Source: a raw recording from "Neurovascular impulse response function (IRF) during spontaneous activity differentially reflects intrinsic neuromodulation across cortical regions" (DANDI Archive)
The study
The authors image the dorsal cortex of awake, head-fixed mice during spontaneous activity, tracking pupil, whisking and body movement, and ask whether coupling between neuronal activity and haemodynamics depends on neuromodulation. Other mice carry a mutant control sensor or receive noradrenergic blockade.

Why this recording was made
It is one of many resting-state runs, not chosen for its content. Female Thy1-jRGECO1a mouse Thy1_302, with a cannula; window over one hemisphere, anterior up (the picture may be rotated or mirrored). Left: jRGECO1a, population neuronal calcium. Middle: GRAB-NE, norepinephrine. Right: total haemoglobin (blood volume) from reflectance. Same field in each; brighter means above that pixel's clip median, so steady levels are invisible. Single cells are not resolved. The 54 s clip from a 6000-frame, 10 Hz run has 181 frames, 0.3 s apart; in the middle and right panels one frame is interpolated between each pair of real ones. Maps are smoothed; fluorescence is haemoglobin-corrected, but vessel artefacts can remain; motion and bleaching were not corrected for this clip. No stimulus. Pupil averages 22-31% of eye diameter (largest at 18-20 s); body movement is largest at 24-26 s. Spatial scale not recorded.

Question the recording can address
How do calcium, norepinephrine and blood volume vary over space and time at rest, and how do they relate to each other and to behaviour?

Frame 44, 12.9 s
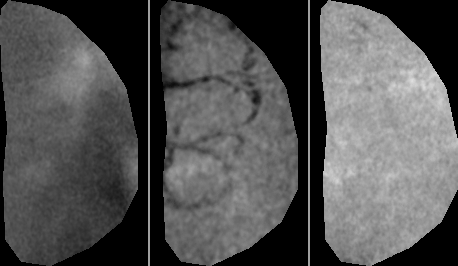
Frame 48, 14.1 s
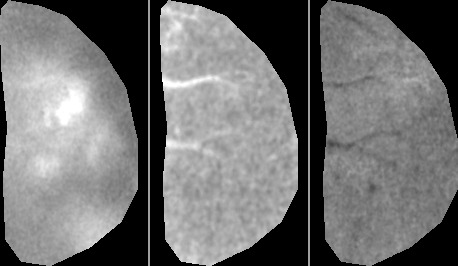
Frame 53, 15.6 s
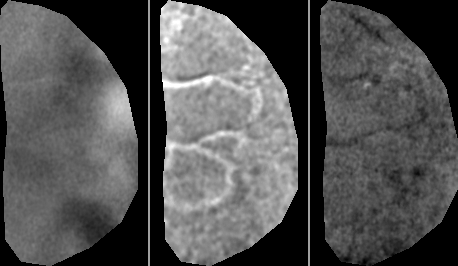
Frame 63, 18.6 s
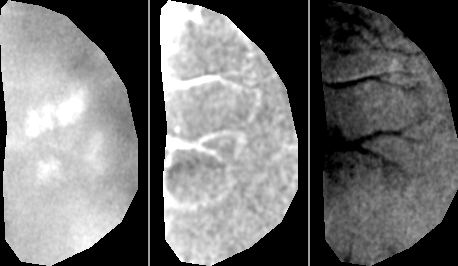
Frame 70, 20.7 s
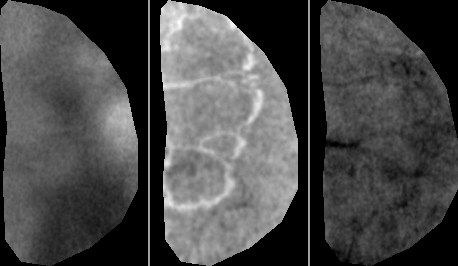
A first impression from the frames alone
Two vessel classes change in order around broad bursts: midline trunks first, pial loops 1 to 3 s later. Seen: the midline trunks are bright in GRAB-NE with the loops faint or absent at 13.8-14.1, 18.3, 47.7 and 51.3 s. The loops then appear or dominate at 15.6, 20.7-21.6, 49.2 (weakly) and 52.2 s. At 26.1 s the trunks show paired edges and the loops follow at 27.0-27.6 s. Notes treat these outlines as one residual-absorption signal, but the order repeats. Inference: trunks may be bridging veins reporting brain movement or sinus pressure at arousal, and loops may be arteries reporting a later loss of volume or calibre. If so, a correction artefact still carries vessel-specific timing.

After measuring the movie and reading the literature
Looping "vessels" are probably an imaging artefact
In this clip the veins running to the midline brighten before the looping outlines at six of six bursts of brain activity, but the loops follow the blood volume of the whole cortex and are probably an imaging artefact along lines of equal brightness rather than a second class of vessel.

The first reader saw midline trunks brighten in the norepinephrine map and a looping network follow 1-3 s later, and proposed veins, then arteries.

The cause of the loops could not be tested directly: raw 470-nm counts and camera settings were not available. The clip is 54 s of a 600 s run with six bursts.

The order is seen. In 6 of 6 calcium bursts loops peak after trunks, by 0.6-3.0 s. Trunk-to-loop asymmetry is 0.41 against a null limit of 0.15. But one held-out half is weak, both sets are often bright together, and six quoted times are interpolated frames. The order repeats in 1 of 3 movies tested: another run of this mouse, not mouse Thy1_307, and reversed with the mutant sensor, whose HbT-locked component has opposite sign.

The loops do not behave like vessels. They have almost no haemoglobin contrast, and follow whole-field haemoglobin at -0.92 with no lag. Haemoglobin plus parenchymal GRAB explains 93% of their trace. In a second run of this mouse they overlap by only 9% after registration on the trunks. Their quadratic response is negative inside and positive outside the ring in 3 of 3 segments and flips in 0 of 2 trunks. HbT-locked ring-like patterns occur in 3 of 4 other movies, one of them patchy. A simpler test, outward shift at low haemoglobin, gives 6 of 6 segments (4 significant), but trunks shift too, in the other direction, so it is weak alone. By inference, loops are equal-brightness contours where detector or processing responds non-linearly (about 75%). A fixed border with a different correction gain remains possible.

Trunks are probably draining veins. Their haemoglobin contrast dips at bursts, and they brighten with the mutant sensor too. Against this, in this clip they show no same-bin relation to body movement, trunk GRAB barely follows trunk haemoglobin (-0.14), and displacement contributes. Trunks lead the haemoglobin fall beyond chance in 1 of 4 other movies.

Could processing make this? Interpolation blurs timing to 0.6 s. Smoothing widens the outlines. Median subtraction hides steady levels but should not draw rings. Display clipping could bend responses and its extent was not measured. The authors' haemoglobin correction is part of the signal.

The nearest paper opened, PMC11931294, already reports an early haemoglobin fall in midline draining veins at locomotion. No new biology is established. The source paper could not be opened. The useful result is a caution: these loops should not be read as vessels before they are plotted against raw counts and the order is averaged over the full run.

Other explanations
1. Loops are pial or dural arteries constricting later (first reader): about 10%. For: right lag and sign. Against: no HbT contrast, other positions in a second run, quadratic sign flip.
2. Loops are a fixed border (sensor expression, tissue regrowth, window glue) with a different correction gain: about 15%. For: closed outlines; the linear model fits this too. Against: 9% overlap between runs, sign flip inside to outside. Growth or refocusing between days could move such a border.
3. Trunk signal is only movement: about 25%. For: paired edges and dipole, displacement t -4.7. Against: burst locking remains after dipole regression (0.49). Axial movement and defocus are untested.
4. Trunk signal contains perivascular norepinephrine: about 10%. For: loads on parenchymal GRAB. Against: brightening in the mutant sensor too.
5. The trunk-loop order is chance: about 10%. Against: beyond the shift null in 2 runs of one mouse. For: six bursts, one held-out half weak, absent in 846.

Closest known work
Nearest, opened: PMC11931294 (Eyre et al. 2025). Same: an early HbT fall in large midline draining veins around behaviour, before other compartments change. Differs: locomotion onset and a later HbT rise there; calcium bursts and a later whole-field HbT fall here, with the trunk marker mainly a GRAB residual. Left as new: no established biology; only the warning that loop outlines are probably not vessels, whose cause is untested.
PMC11177117 (opened in passages): similar imaging and correction; no contours mentioned in those passages.
PMC9188588 (opened in passages): sCMOS pixel artefacts; no dual-gain contour found.
PMC12119086 (not opened; opening seen): haemodynamic occlusion in GFP imaging.
PMC4181491 (not opened; abstract seen): dural vessels constrict during locomotion.

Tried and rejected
First masks were empty because ICA maps were not normalised; fixed in a check. Loop HbT contrast: none. Full saturation inside rings: noise inside 0.26-0.29, outside 0.28-0.30, so not supported. Loop-specific delay after the raw-brightness model: at most 0.22 at positive lags, with -0.48 at -0.6 s. Outward-shift test: trunk controls also shift, so not used alone. Body movement with trunks in this clip: no same-bin link. Order in 846: not found; 772: inside null. Literature on dual-gain contours: none found. Not run: inside/outside test in 820, loops against a registered artery map from 834, fraction of display-clipped pixels, raw counts.

